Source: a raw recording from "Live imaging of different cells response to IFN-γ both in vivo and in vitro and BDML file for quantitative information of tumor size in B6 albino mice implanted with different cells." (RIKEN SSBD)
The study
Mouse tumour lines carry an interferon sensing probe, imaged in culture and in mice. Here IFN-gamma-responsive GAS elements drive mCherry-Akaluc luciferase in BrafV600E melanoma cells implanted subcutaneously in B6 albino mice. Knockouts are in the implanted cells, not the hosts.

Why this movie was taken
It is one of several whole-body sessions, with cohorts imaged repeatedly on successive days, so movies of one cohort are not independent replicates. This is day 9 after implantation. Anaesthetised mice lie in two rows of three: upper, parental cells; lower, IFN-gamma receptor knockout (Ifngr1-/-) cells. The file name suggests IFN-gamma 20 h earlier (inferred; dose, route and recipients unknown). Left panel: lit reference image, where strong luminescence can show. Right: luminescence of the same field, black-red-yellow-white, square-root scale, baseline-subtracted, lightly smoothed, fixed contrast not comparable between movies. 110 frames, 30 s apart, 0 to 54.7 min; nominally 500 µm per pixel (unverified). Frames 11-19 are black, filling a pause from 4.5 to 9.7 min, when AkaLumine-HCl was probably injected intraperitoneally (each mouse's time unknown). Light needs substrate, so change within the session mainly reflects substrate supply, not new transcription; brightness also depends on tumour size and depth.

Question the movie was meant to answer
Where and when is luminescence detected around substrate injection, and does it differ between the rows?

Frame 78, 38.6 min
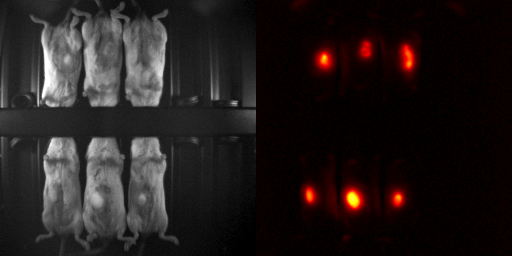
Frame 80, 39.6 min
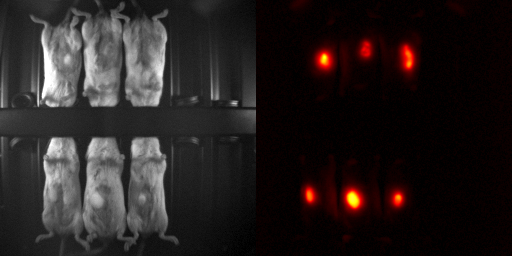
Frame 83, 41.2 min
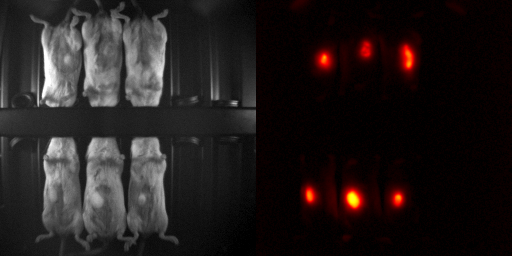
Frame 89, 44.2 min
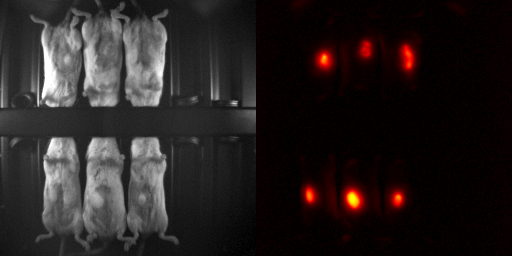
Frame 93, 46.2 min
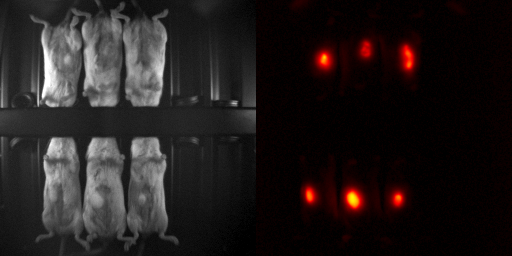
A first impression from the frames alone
One tumour's Akaluc output swings up to about twofold, repeatedly, with maxima 3-4 min apart. Seen: maxima near 36-37, 39.6, 43.2, 47.2 and 51.2-51.7 min, with lows near 38.6, 40.6-41.2, 44.2, 49.2 and 53.2 min. There is also a smaller bump at 45.2 min. The host lies still, glow scattered onto the neighbouring flank follows, and the lit image agrees, so emission itself changes. Established: enzyme synthesis and turnover are too slow for this, and Akaluc needs substrate, ATP and oxygen. Inference: a recurring change in perfusion, oxygen or breathing modulates the reaction. The intervals look roughly regular and may lengthen, but there are few cycles and 30 s sampling could alias faster events. If real, light could report minute-scale tumour physiology, and a single endpoint reading could err nearly twofold.

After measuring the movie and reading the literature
One mouse tumour's glow waxes and wanes irregularly
In a motionless anaesthetised mouse, the light from one of six implanted melanomas repeatedly rose and fell by up to about twofold, peaks coming two to five minutes apart; unsteady blood or oxygen supply is the likeliest cause, but none was measured.

Not testable here: tumour oxygen, blood flow, breathing and temperature were not recorded, so the cause stays an inference. What is seen is a change of light in one of six grafts.

Akaluc light depends on enzyme, substrate, ATP and oxygen. After injection it should rise and decay smoothly, and the three receptor-knockout grafts nearly do so, with residual variation of 1.4-2.0% [10]. The upper-left parental graft becomes unsteady near frame 46, and over frames 72-110 swings with an SD of 18% and peak-to-trough ratios of 1.5-1.9 [10,13,26]. The first reader's peaks and lows are essentially right.

The change is real at the body surface. The separate lit image carries it (r = 0.97), as does glow on the neighbour's flank (r = 0.975), while the host shifts by no more than 0.1 pixel [11,26]. Core and rim change together [13,26]. Display conversion, smoothing or frame selection cannot have produced it: every frame was used, one fixed contrast applies, and grafts processed identically stay steady. Processing could slightly alter the size of the swings; raw counts were unavailable.

Regularity is only hinted at. A damped process with a preferred interval near 3.3 min fits better than simple red noise, but surrogate tests are not significant (p = 0.06-0.42) [13,38]. Intervals range from 2.0 to 4.5 min [11].

Across five movies, 6 of 41 graft recordings reach 5% variation, and none matches this one [38]. The nearest, on day 7, is probably the same mouse; its position is quiet on day 5 [14,26]. A May graft varies by 7.6%, but its lit image does not confirm it (r = 0.07) because it is too dim there [14,38]. Knockout-side grafts are among the six, so genotype is no sufficient cause.

I favour unsteady supply of blood and oxygen. Falls of up to 32% in 30 s look too fast for substrate washout [38], and luciferase light is known to fall in hypoxic or hypoperfused tumours [22]. A second graft's single dip and recovery fits [10]. Against this, the mice probably breathed over 95% oxygen [20] and known tumour cycles are mostly slower [21,32]. Haemoglobin absorption is not excluded: the lit test argues against it in this graft, slightly the other way in the second, and the illumination wavelength is unknown [19]. With one graft per host, local and host-wide causes cannot be separated.

The probable source paper sampled every 30 s and kept the session maximum [20]; its text does not discuss swings [20,27], and its figures were not viewable. The nearest paper opened is PMC3723249, where hypoxia was imposed [22]. What remains new, within ten searches, is a spontaneous minute-scale case. Its practical point is narrow: a reading of such a tumour can err nearly twofold.

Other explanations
1. Changing blood volume or oxygenation in tumour or skin that screens red light, 18%. For: halo swings slightly more than core (relative slope 1.12 v 0.89 [11]). Against: in P1 the lit image changes no more per unit luminescence in fast swings than in slow change (143 v 163 [19]); skin beside the graft barely changes (slope 0.005-0.009 [19]). P3 goes slightly the other way (152 v 134 [19]), and illumination wavelength is unknown, so not excluded.
2. Host-wide change in breathing, anaesthetic depth or blood pressure of this mouse: acts through the same supply route and is part of the 65% (about 25%). One graft per host, so inseparable from a tumour-local cause. A shared gas or camera fault is unlikely on day 9: other mice steady, removal of the common signal leaves P1 at 17.6% [38].
3. Posture or breathing geometry too small or fast for the lit frames, about 5%: registration sees none [11,26].
4. Display, camera, lamp or processing artefact, under 3%.
5. Other metabolic causes (ATP, pH, temperature), about 8%; untested.
6. Transcription or enzyme turnover, under 1%: too slow (established knowledge).
Genotype is not a needed cause: parental grafts fluctuate most in July days 7 and 9, but these are three probably identical mice, and elsewhere knockout-side grafts do (July day 5 L3, May L1) [14,38].

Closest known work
Nearest: PMC3723249, opened (passages) [22]: luciferase tumour light falls with hypoxia and hypoperfusion. Same principle; conditions imposed. Left as new: spontaneous, repeated minute-scale swings in one undisturbed Akaluc tumour.
PMC3427339, opened (passages) [35]: dynamic bioluminescence over 40 min reports tumour vascular shutdown; drug-induced, hour scale.
PMC2910476, opened (passages) [34]: minute-sampled tumour light curves attributed to blood supply, warning on fixed-time readings; no oscillation in passages read.
PMC4647875, opened (passages) [21]: spontaneous tumour oxygenation fluctuations by MRI under isoflurane, at or below 1 mHz; not luciferase.
PMC7793090, opened (passages) [32]: cyclic hypoxia review, 2-5 cycles per hour, coordinated across vessel networks.
PMC11541430, opened (passages) [37]: cyclic hypoxia periods from seconds to days.
PMC6297191, opened (passages) [33]: photoacoustic baseline variability of anaesthetised subcutaneous tumours, 75 min.
PMC12221400, opened (passages) [36]: review of spontaneous hypoxic pockets seen with a bioluminescent reporter in mouse cortex; different tissue and luciferase.
PMC10511040, opened [20,27]: probable source.

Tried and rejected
Motion: no tracking shifts [11,26]. Lamp or global brightness: skin ratios between mice vary 0.14-0.25%, slope 0.002-0.005 [13]. Sustained oscillator: not established; AR(2) preferred over AR(1), surrogates p = 0.06-0.42 [13,38]. Sawtooth: step skew -0.6 in P1 but +0.32 in day-7 U1 and +0.94 in May L1 [13,26]; dropped. Common drive: removal of the other grafts' median does not reduce P1 (17.5 to 17.6%) [38]; shared event in May [14]. Independent parts within tumour: one mode explains P1 [13]. Absorption: lit test does not support it in P1, weakly opposite in P3, wavelength unknown [19]. Genotype: inconsistent [14,38].

